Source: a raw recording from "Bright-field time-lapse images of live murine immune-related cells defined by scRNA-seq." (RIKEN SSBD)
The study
The depositors filmed single live mouse cells, then isolated each with an automated cell picker and assigned its type by single-cell RNA sequencing. One set covers three cell lines (T cell, leukemia, hematopoietic progenitor); another covers primary CD4+ T, CD8+ T and B cells from blood.

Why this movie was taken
It is one of many recordings in a collection pairing live-cell images with sequencing-defined types, and was not chosen for any event. It shows one cell of the leukemia line, imaged in a mixture of the three lines (mixture inferred from the file name). Greyscale bright field, Nikon Ti2-E inverted microscope, 20x objective, one focal plane; brightness is optical contrast and depends on focus, with no reporter. 30 frames, 1 min apart, 0 to 29 min. The field is 32 x 32 µm (0.08 µm per pixel as shown, enlarged 4x from 100 x 100 pixels), with fixed contrast. The crop appears re-centred on the cell in each frame (inferred), so travel across the dish cannot be read. No treatment is recorded; medium, temperature and substrate are unknown.

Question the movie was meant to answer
What do the shape, outline and internal texture of a leukemia-line cell look like over 29 min, and do they change?

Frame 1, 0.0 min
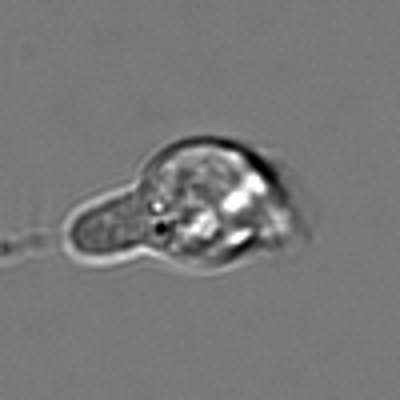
This leukemia-line cell is strongly polarised rather than a resting sphere: a rounded body about 11 µm across extends a blunt lobe roughly 6 µm long and 4–5 µm wide. Blood-lineage cells generally shape themselves through an actin–myosin cortex beneath the plasma membrane. Local actin polymerisation pushes out pseudopods, while contraction can squeeze cytoplasm into blebs or gather the rear into a uropod.

The lobe's smooth outline and fairly even interior suggest cytoplasm holding few large organelles. The body is coarsely textured, with strongly refracting patches and two compact granules or vesicles near the neck. These are probably vacuoles, lipid droplets or folded surface, but unlabelled bright field in one focal plane cannot identify them, and the nucleus is not clearly delimited. Opposite the lobe, the margin tapers into a ragged, faint fringe, perhaps a thin lamella or an adhering tail. A thin strand lies beyond the lobe's tip; it could be a retraction fibre, a neighbour's process or debris.

The cell's intact, sharply bounded outline gives no clear sign of lysis. One frame cannot tell whether the lobe is a leading pseudopod, a large bleb or a trailing uropod. The recording tests whether this asymmetry persists or remodels over 29 min without recorded treatment; re-centring hides the travel that would reveal front and rear.

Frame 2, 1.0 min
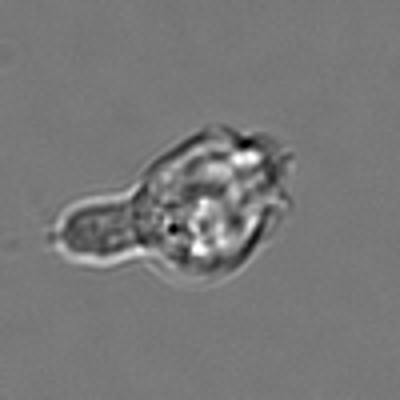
The cell is remodelling its body within a minute while keeping its polarity. The lobe holds nearly the same length and width, but the domed body becomes angular. At the pole opposite the lobe, the faint tapering fringe gives way to short, irregular projections. Such turnover is fast enough for actin-driven ruffling, with cortical contraction probably reshaping the body behind it.

This contrast modestly favours the lobe being a stable rear, or uropod, with the ruffled pole as the active front; a persistent pseudopod remains possible without travel data. A large bleb is less favoured, since blebs usually expand and retract within a minute or two.

Inside, the refracting patches have rearranged, and one compact dark granule probably remains near the neck, about 1 µm farther into the body. Cytoplasmic flow or whole-body rotation could do this, although a focus change would also alter texture. The strand beyond the lobe is fainter, and a small dark point now sits at the tip, compatible with a tether but not proof of one.

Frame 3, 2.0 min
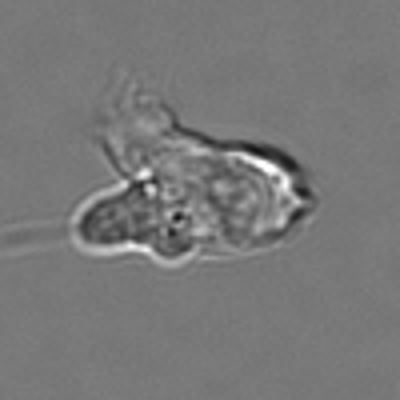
The cell has moved its ruffling to a new site within a minute, opening a thin sheet on the flank beside the lobe's neck. This fringed veil, about 6 µm across with faint finger-like edges, looks like an actin-driven lamella. The pole opposite the lobe has lost its ragged projections and drawn into a smooth point, so my reading of it as an established front is weakened: protrusive activity is not fixed there.

The lobe persists, and the strand beyond it now runs from its tip out of the field as a clearer double-edged band. That favours a membrane tether or retraction fibre on a uropod-like rear, though a neighbour's process remains possible. A smooth bulge about 3 µm wide beside the neck is probably a bleb or cytoplasm squeezed out by cortical contraction.

The body has lost most of its bright patches, suggesting flattening or a focus shift. The newly visible rounded zone toward the pointed end may be the nucleus; two dark granules stay near the neck.

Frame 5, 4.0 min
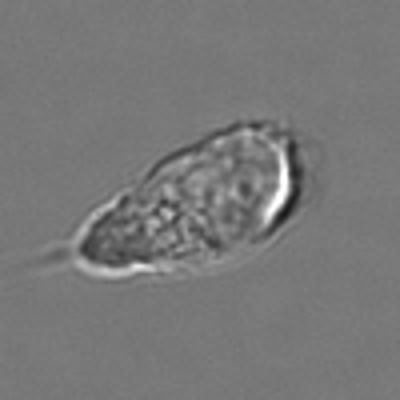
The cell withdraws its flank veil and settles into a streamlined teardrop, probably as actin protrusion shifts site and cortical contraction smooths the sides. By 3 min the veil and the small bulge beside the neck are gone. Such a short life suits a bleb. The body has rounded up, and new ruffles with a spike about 3 µm long stand at the pole opposite the lobe. A minute later most of these have gone, leaving a broad, blunt end with a small ragged corner, and the body has re-elongated to about 19 µm.

The lobe never moves to another pole, and its neck now blends into the body. With the strand again leaving its tip, this strengthens the uropod reading, though travel remains hidden. A bead seen near the strand at 3 min may be a swelling on a tether.

Granular cytoplasm gathers between the lobe and a clearer rounded zone toward the blunt pole, probably the nucleus with a nucleolus-like spot. Migrating leukocytes often pack organelles behind the nucleus this way, but focus also affects this texture.

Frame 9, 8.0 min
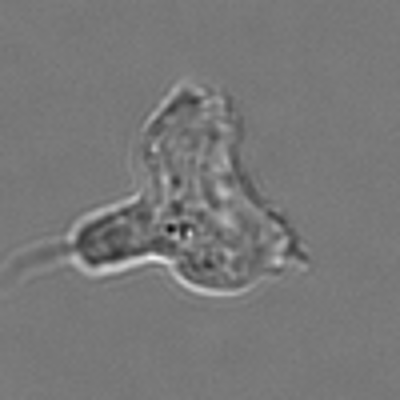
The cell abandons its single blunt front and splits its protrusion between two poles, while the lobe stays put. The teardrop was therefore only a brief pose, not a settled state. By 5 min the body bulges on one flank and a neck re-forms. By 6 min the body has swung into an oval about 15 by 10 µm, standing nearly at right angles to a lobe that has lengthened to 7–8 µm with parallel sides, consistent with contraction at the neck. This swing reverses at once: at 7 min the body lies along the lobe's axis again and spreads into thin veils, folded ridges and a spike about 4 µm long, probably actin-driven ruffles. A minute later a broad arm about 9 µm long stands across the axis, and a smaller pointed front remains roughly opposite the lobe.

Competing fronts are common in leukocytes that are turning or lack a directional cue; which applies here is unknown. The persistent lobe and its strand, now curved, further favour a uropod with a tether. Compact granules recur at the neck, 7–10 µm from the lobe's tip, so organelles probably stay anchored near the rear. The presumed nucleus is no longer distinct; streaks along the arm could reflect its deformation or surface folds.

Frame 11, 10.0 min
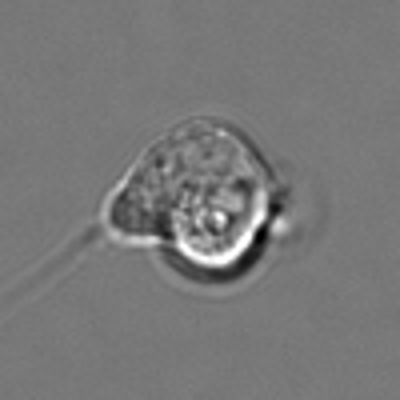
The cell pulls in its competing fronts and gathers into a compact, thicker body, probably because cortical contraction now outweighs actin-driven protrusion. At 9 min the two arms had merged into one broad body about 17 µm long, lying across the lobe's axis with a smooth outer edge and a ragged corner. A minute later it measures only about 14 µm, and the cell's projected area has fallen by about a fifth from its 8 min value. A steep, strongly refracting dome on one side suggests cytoplasm heaping up or lifting off the substrate, though defocus adds to that rim. The faint rounded halo beyond it may be an out-of-focus bleb or veil.

The lobe shortens and broadens into a blunt cone, losing its neck on one flank, so this rear is persistent in position but not in form. Its strand goes from wavy to straight, as a slack tether would under tension.

The paired granules separate from about 1.6 to 2.7 µm by 9 min, so they are not fixed to each other. Both nevertheless stay 7–10 µm from the lobe's tip while the body swings across it, which still fits loose anchoring near the rear.

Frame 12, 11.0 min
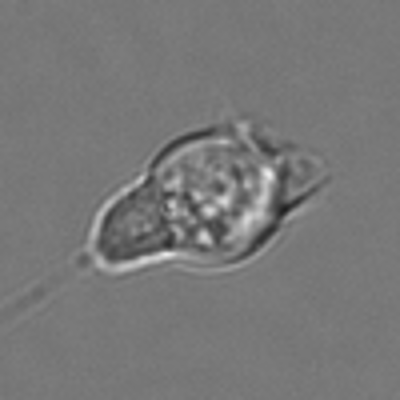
The cell restores a single long axis: its competing side fronts are gone, and a thin, pointed veil about 4 µm long now extends from the pole opposite the lobe. Actin polymerisation probably drives this sheet, while cortical contraction draws in the flanks. The cell lengthens from about 14 to 20 µm, and the heaped dome loses its steep rim, consistent with cytoplasm redistributing along the axis as well as a focus change.

The neck re-forms on both sides and the lobe returns to about 6–7 µm, so its blunt cone was a reversible contraction state. The straight strand lies nearly in line with the new veil, as expected for a rear tether behind a front. A bead about 1 µm wide at its base may be a membrane swelling.

Coarse granules stop sharply at the neck, leaving the lobe smoother. The constriction may hold them back, or the lobe may contain something large, even the nucleus, so my placement of the nucleus in the body remains unproven.

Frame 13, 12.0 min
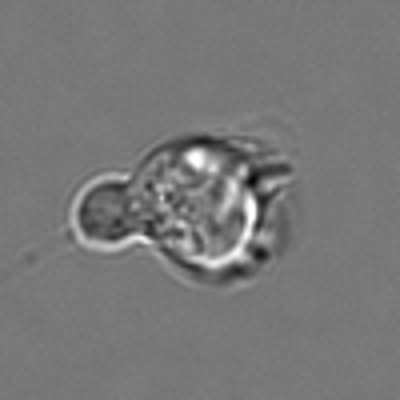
The cell rounds up again within a minute, probably because cortical contraction pulls its front back toward the body. The pointed veil gives way to a folded ridge about 3 µm long and a faint low skirt around the front, and total length falls from about 20 to 17–18 µm. The steep, strongly refracting body rim suggests thickening, though focus contributes.

The lobe shortens to about 5 µm and becomes nearly spherical, as a pressurised pouch behind a contracted neck would. It also swings out of line with the strand, which keeps its direction and now leaves the lobe off-tip. That suggests the strand is anchored outside the cell. A bead lies 4–5 µm out along the strand while a small swelling remains at its base. A fainter swelling already stood about 5 µm out a minute ago, so this is more likely that one sharpening, with the strand around it thinner, than the basal bead sliding outward.

Fine granules now reach the neck and one dark granule lies inside the lobe, so the constriction is not an absolute barrier. The body's frontal half is smoother, modestly favouring the nucleus there.

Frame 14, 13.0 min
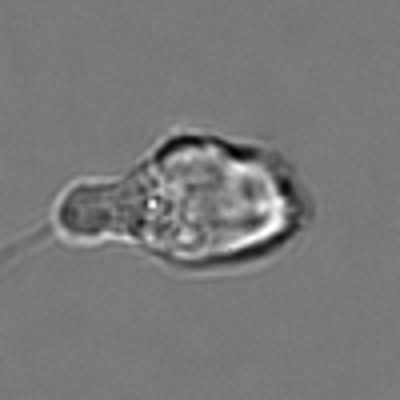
The cell swings back from its rounded pose to an elongated one, so the shape cycle of the last few minutes now reads as repeated contraction and re-extension along a kept axis. Length rises from 17–18 to about 20 µm as the body tapers toward the front. The folded ridge is gone and only a small, faint cap remains there, so cytoplasm moving forward under cortical squeezing probably contributes more than a new actin sheet.

The lobe stretches from about 5 to 6 µm and narrows into a finger, while its neck widens into a sloping shoulder. Relaxation at the neck, or pull from the strand, could explain this. The strand again meets the lobe's tip region and runs straight, which fits a loaded tether; its double edge probably only means that a thin filament lies out of focus. The bead cannot be followed with confidence.

Granules crowd the rear of the body beside a rounded vesicle-like structure about 2 µm wide, probably a vacuole. The smoother region ahead again favours a nucleus in the body, though no nuclear boundary is resolved.

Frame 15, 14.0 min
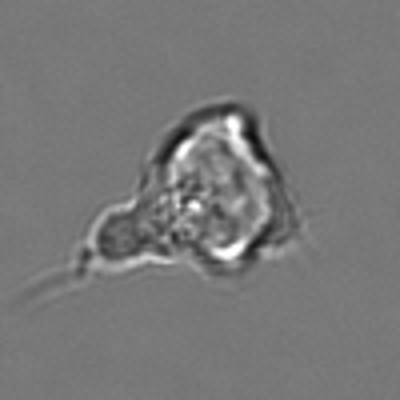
The cell breaks off its elongated pose and spreads sideways, so the 13 min picture of contraction and re-extension along one kept axis was too simple: the body also repeatedly swings across it. Length falls from about 20 to 17 µm while the body widens from about 11 to 13 µm, a milder version of the 9 min pose, when it spanned about 17 µm crosswise. Actin protrusion has probably shifted to the flank, with cortical contraction shortening the old front. A thin triangular veil about 3 µm wide, ending in a fine point, remains on the side away from the lobe, so the front is again divided.

The lobe shortens to about 4 µm and rounds up, but stays the rear. Its strand now curves, suggesting less tension, and a dark, double bead sits where it joins the lobe, probably a membrane swelling.

Granules still cluster between the lobe and the smoother part of the body, now reaching deeper into it. The lobe looks too small to hold a whole nucleus, which further favours a nucleus in the body, though none is resolved.

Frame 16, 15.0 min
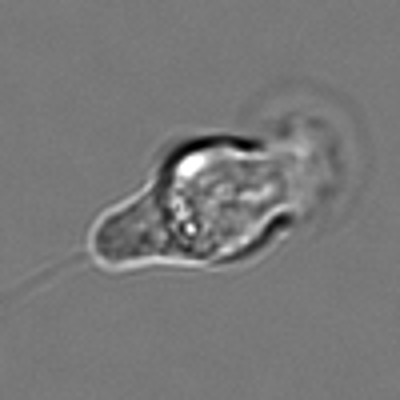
The cell ends its sideways spread and throws a single large front out opposite the lobe, so its flank excursion lasted only about a minute. The body narrows from about 13 to 10–11 µm, while overall length rises from about 17 to roughly 21 µm including the new front. That front, about 7 µm across, is blurred and ringed by diffraction haloes while the lobe's outline stays sharp, so it probably lies outside the focal plane, perhaps a ruffle or bleb-like protrusion lifted off the substrate. The body's sides pinch inward just behind it, which suggests cortical contraction pushing cytoplasm forward alongside actin assembly. This also makes an out-of-focus protrusion a likelier cause of the 10 min halo.

The lobe lengthens to about 6 µm and broadens into a cone. Its strand straightens, consistent with renewed tension, and the basal bead is gone, so that bead was not a lasting attachment structure.

Granules and a bright, dark-rimmed vesicle now form a band across the rear of the body, behind a smoother region that still fits an unresolved nucleus.

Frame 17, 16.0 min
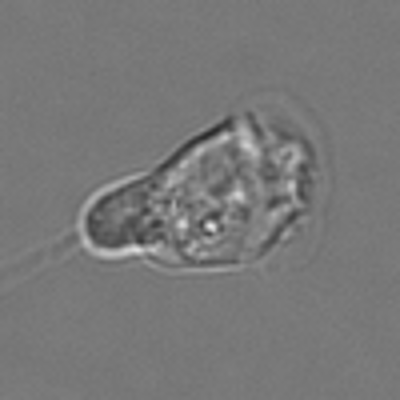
The cell converts its lifted, blurred front into a broad fan within a minute, probably as the protrusion settles toward the substrate and actin rebuilds it into folded ruffles. The front is now mostly resolved, with a sharp corner on one flank and ragged ridges; a faint halo remains, so part may still be raised, and a focus change could contribute. The waist behind it has opened from about 7 to 10 µm, while the body itself stays 10–11 µm wide and the cell shortens only slightly, from about 21 to 20 µm. Cytoplasm has therefore probably filled the base of the front rather than spreading the whole body. The body's steep, refracting rim fades, which could mean a lower profile or only a focus change, since the projected area hardly changes. A thin, smooth margin along the opposite flank resembles a low lamella.

The lobe keeps its rear position and straight strand, but rounds up as a notch returns on one side of the neck.

The band of granules disperses through the rear body and neck. The dark-rimmed vesicle, if the same one, lies 2–3 µm farther from the lobe's tip, consistent with forward cytoplasmic flow. No nuclear boundary is resolved.

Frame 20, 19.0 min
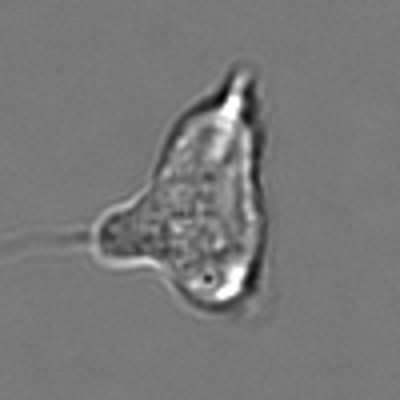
The cell abandons its fan-shaped front and rebuilds itself across the lobe's axis, repeating the sideways swing of 8–9 min about as fully, and that of 14 min more strongly. By 17 min a smooth dome about 7 µm high has bulged from one flank while the old front still stands, ragged and haloed. The dome's clean outline suggests cytoplasm pushed out by cortical pressure; a minute later its tip carries refracting ruffles, so actin has probably taken over, and the old front is collapsing. By 19 min the body spans about 19 µm crosswise, from a thick, pointed spike to a blunt dome, and the former front has become a smooth side.

The lobe shortens from about 6 to 4–5 µm, yet it and its strand persist, so the rear outlasts another change of front.

Granules occupy the lobe-side and blunt half, leaving the spike half smoother, possibly because the nucleus shifted there. The vesicle seems to jump several micrometres and its centre reverses contrast, so identity is uncertain and my inference of forward flow from it is weak.

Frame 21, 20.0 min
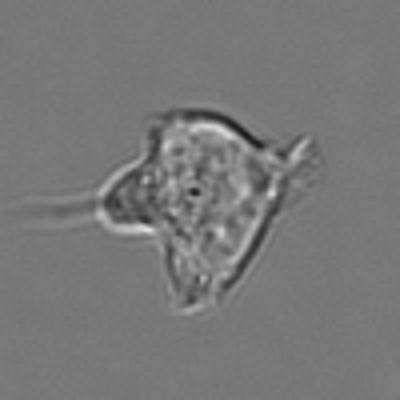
The cell dismantles its crosswise pose within a minute and reopens a front opposite the lobe, so this sideways swing was also transient. The spike is withdrawn into a smooth, rounded shoulder, and the blunt dome shrinks to a narrower, ragged end; crosswise span falls from about 19 to 16 µm. Cortical contraction probably pulls in both arms while actin assembly resumes on the side that was smooth a minute ago, where a thin veil about 4 µm long now stands with a rod-like fold or spike.

The strongly refracting patches at both arms disappear, consistent with heaped cytoplasm draining back from the arms. The projected area hardly changes, so the cell redistributes rather than spreads, and focus may contribute. The lobe keeps its place but becomes a more pointed cone, and its strand straightens, as renewed pull on a tether would produce.

Granules now reach both flanks, which weakens my suggestion that the nucleus had moved into the spike half. A dark granule sits mid-body, but whether it is the one previously in the dome is uncertain.

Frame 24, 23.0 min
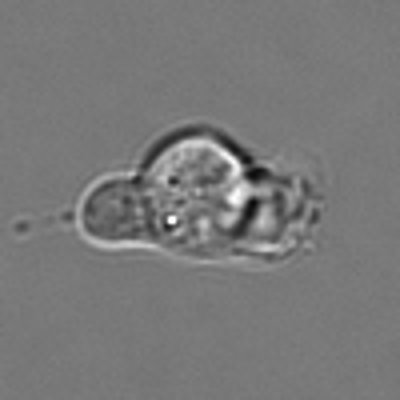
The cell draws its crosswise arms back into one long axis, then builds a thick, folded front opposite the lobe. By 21 min both arms are gone and the body is an oval about 12 µm wide, with a narrow spike in front and a faint low sheet along one flank. The spike becomes a forked ruffle by 22 min, when the cell is about 22 µm long, then a ragged front 6–7 µm across. Its heavy refracting bars suggest stacked actin ruffles, partly out of focus.

The lobe swells from about 5 to 6 µm wide and rounds off, so contraction of the body probably squeezes cytoplasm rearward as well as forward.

The strand goes from a wavy band to a thin thread with two beads. Membrane tethers can pearl like this when tension changes or their core is lost, but detachment or defocus remains possible.

The mid-body dark granule stays about 8 µm from the lobe's tip throughout, about 3 µm from a bright granule at 22 and 23 min. Holding that distance while the body swings from crosswise to lengthwise supports my idea that rear organelles are anchored.

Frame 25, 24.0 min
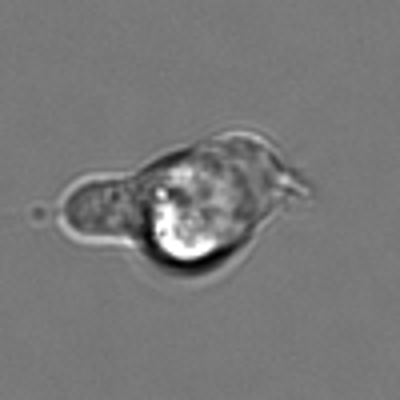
The cell dismantles its thick, folded front within a minute and shifts its bulk to the opposite flank, so the stacked ruffles were another short-lived build. The ragged sheet and heavy refracting bars give way to a smooth, low shoulder tapering to a small fold or spike about 3 µm long. Cortical contraction probably draws the membrane back while actin disassembles there.

The dome on one flank flattens into a slope, and the other flank swells into a steep, strongly refracting bulge beside the neck. Cytoplasm heaping up under contraction, or the body rolling about its long axis, could explain this, with focus exaggerating the rim.

The lobe narrows slightly and lengthens from about 5 to 6–7 µm, becoming a finger again. Only one bead is clear on its faint strand, so the tether's state is uncertain.

A bright granule now abuts a dark one, and another dark granule lies in the lobe. The abutting pair lies 8–9 µm from the lobe's tip, about where the earlier bright and dark granules were. That keeps rear anchoring plausible, but their identities are unsure.

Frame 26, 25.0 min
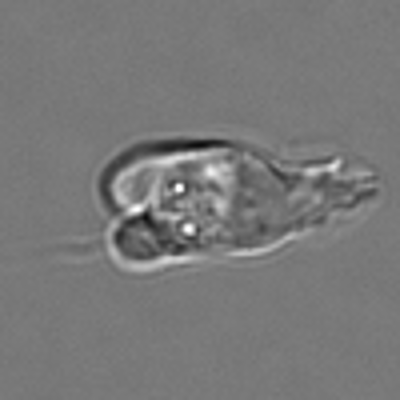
The cell now pushes out at both ends, rebuilding a ruffled front while a second rounded pouch swells beside the lobe. The small frontal spike becomes a ragged sheet about 7 µm long with finger-like folds, probably driven by renewed actin assembly, and the cell lengthens from about 20 to 22 µm.

The flank bulge of a minute ago has flattened and the new pouch stands on the opposite flank, almost level with the lobe's tip. Its smooth outline and a granule-free pocket about 3 µm across behind a faint inner arc suggest a bleb, the arc perhaps marking the old cortex. Rolling about the long axis could also carry one bulge to the other side.

The lobe shortens to 4–5 µm and rounds up. Its strand again appears as a double-edged band without the bead, so thinning at 23–24 min was not lasting detachment.

Two bright granules, 3–4 µm apart, sit in the granular rear half, which ends sharply at a smoother zone that may hold the unresolved nucleus.

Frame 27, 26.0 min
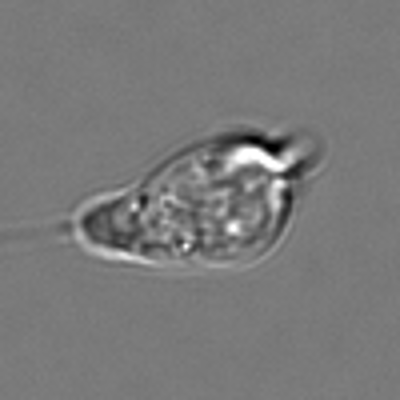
The cell pulls in both of the protrusions it made a minute ago and contracts into a teardrop, probably as cortical tension drives cytoplasm back into the body. The ragged frontal sheet is gone. In its place a single rounded knob, about 3 µm across and blurred, stands on one corner of a smooth, blunt front. It could be a raised bleb or a collapsed ruffle. The strongly refracting crease at its base suggests steeply heaped or folded cell surface, with focus adding contrast.

The pouch beside the lobe has vanished within a minute, which fits a bleb that its cortex has retracted, although rolling is not excluded. The lobe broadens into a cone that merges with the body, and its strand runs straight from the tip, as a tensed tether would.

Granular texture now extends nearly to the front, and the sharp border with the smoother zone is lost. That weakens my use of that zone to place the nucleus. Three bright granules are visible, from the neck to the frontal half, but none can be matched securely to the earlier pair.

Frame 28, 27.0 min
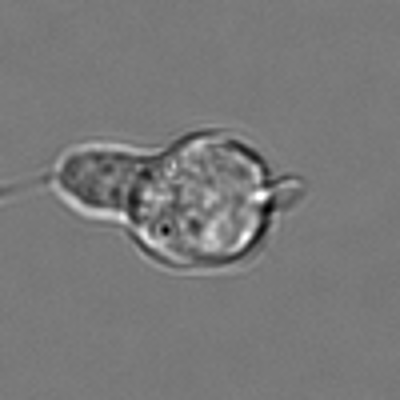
The cell re-forms the neck between lobe and body, probably as a contractile actin–myosin cortex tightens there, squeezing cytoplasm into both compartments. Total length stays near 20 µm, but the teardrop becomes a nearly round body about 11 µm across with a blunt lobe 6–7 µm long, close to its pose at the start. The cell therefore returns to a similar shape rather than progressing to a new one.

The frontal knob gives way to a thin folded flap about 3 µm long, now roughly opposite the lobe, and the heavy crease shrinks to a small refracting spot at its base. That favours a collapsing ruffle over a bleb, though the flap may be a new protrusion.

The strand still meets the lobe's tip, now at a slant, as an external tether would if the lobe swung.

Several dark granules lie inside the lobe, so the neck does not exclude organelles. The three bright granules are no longer distinct, while a sharp dark one appears in the rear body; focus can reverse granule contrast, so my earlier bright-versus-dark matching is unreliable.

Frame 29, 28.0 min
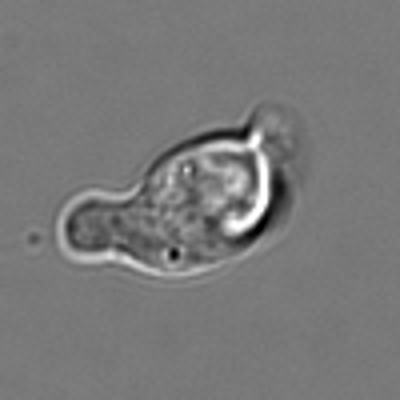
The cell expands its small frontal flap into a blurred veil about 4–5 µm across, probably through renewed actin assembly or a bleb-like outpush raised off the substrate. The bright spot at the flap's base is still present beside the veil, so the flap at 27 min now looks more like a starting protrusion than the collapsing ruffle I favoured.

Behind the veil, a strongly refracting arc borders the front of the body, while a faint, low margin runs along one flank. The cytoplasm is probably heaped into a steep shoulder above thinner membrane, as cortical contraction would produce, with focus adding contrast. The lobe shortens from 6–7 to about 5 µm and rounds off, and one side of its neck opens into a slope.

The double-edged strand is no longer resolved; only a bead about 2 µm beyond the lobe's tip remains. It could mark a pearled or broken tether, or a strand out of focus. A sharp dark granule, probably the one seen a minute ago, stays 9–10 µm from the lobe's tip, near the flank.

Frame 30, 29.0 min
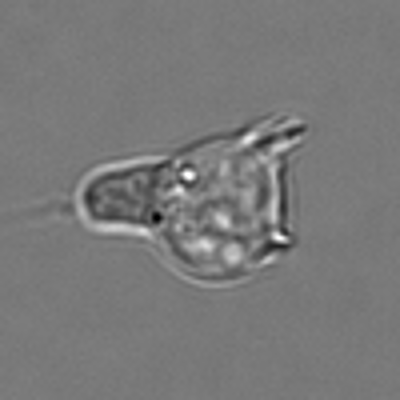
The cell draws its front into a taut, nearly straight edge about 6 µm wide, held between two corners. The blurred veil has become a stiff, folded spike about 5 µm long at one corner, with a smaller point at the other. Folding of this kind favours an actin ruffle over the bleb I allowed at 28 min. The steep shoulder disappears as the opposite flank rounds out, probably because cytoplasm redistributes under cortical tension, although focus contributes.

The lobe lengthens to about 6 µm. Its strand is visible again, so the missing band at 28 min was not a broken tether.

If they are the same granules, a dark one moves from about 9 to 6 µm from the lobe's tip and a bright one from 11 to 9 µm, which suggests rearward flow. Newly distinct bright, rounded structures in the flank may be vacuoles.

Over 29 min, the cell keeps one uropod-like pole while rebuilding its fronts every minute or two. Travel and the nucleus's position remain unresolved.

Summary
This leukemia-line cell keeps one stable pole while continually rebuilding the rest of its surface. A blunt lobe, about 4–8 µm long and trailing a thin strand or beads, is present at 0 min and never changes pole through 29 min. It resembles a uropod, which in other leukocytes is the contractile rear, but contractility and travel are not seen here. Elsewhere, protrusions form and vanish within about 1–3 min, probably because actin polymerisation pushes out ruffles and cortical actin–myosin contraction pulls them back.

The body swings crosswise at 6, 8–9, 14 and 17–19 min, gathers into a compact, strongly refracting form at 10 min, and returns to a long axis at 7, 11, 15 and 21 min. The front appears as a lifted, blurred protrusion at 15 min, a fan at 16, stacked folds at 23, a small spike at 24, and a taut edge between two corners at 29. At 27 min the pose resembles the start, so the cell fluctuates around a polarised state rather than progressing to a new one.

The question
The movie answers the question clearly for shape and outline, but only partly for internal texture. The cell is a granular, rounded or angular body, about 10–13 µm wide when lengthwise and up to 19 µm across when crosswise, with a smoother lobe. Its outline changes every minute, while the lobe persists (0, 10, 15, 24 and 29 min). The overall length varies between about 14–15 µm at 10 min and 22 µm at 22 and 25 min.

The texture also changes: refracting patches, granules and vacuole-like structures appear, move or disappear. One feature is steadier: the most compact granules usually lie 6–10 µm from the lobe's tip, near or just ahead of the neck, with exceptions such as 18 and 26 min. This fits organelles kept near a uropod, as endo-lysosomes are in migrating T cells (PMC13503823). Focus and cell thickness alter the same contrast, so individual granules cannot be followed securely, and no nucleus is resolved. One cell cannot show what is typical of the line, and re-centring hides migration.

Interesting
1. The rear outlasts every front. This could mean that rear contractility holds polarity while fronts compete without a steady cue; in Dictyostelium a contractile rear cortex suppresses protrusions there (PMC7465517). Simple adhesion of this pole is an alternative. I am confident of the persistence, moderately so of the uropod identity. Uncropped tracking, with labelled myosin and ERM proteins or CD44, with and without a ROCK inhibitor, would test it.

2. The strand straightens, curves, beads and fades, yet is visible again at 29 min. Isolated beads recur at 3, 7, 12, 23–24 and 28 min and the strand is seen again within a minute or two, so beading is reversible, or partly a focus effect. Its direction also swings by about 35° between 10 and 20 min, as if the cell pivoted about a distant anchor. It may be a membrane tether or retraction fibre whose tension resists the cell. In another recording of this line a similar strand stays with one pole as that pole turns, which makes a chance neighbour's process less likely. My confidence is moderate. A membrane dye, a wider field and laser cutting of the strand would show its origin and whether the lobe recoils.

3. Smooth bulges beside the lobe vanish within about a minute (2–3 and 25–26 min), suggesting that cortical pressure drives blebs alongside actin ruffles. My confidence is moderate, since body rolling could mimic this. Fast three-dimensional imaging of membrane and F-actin, with blebbistatin (non-phototoxic form) or Arp2/3 inhibition, would separate the mechanisms.

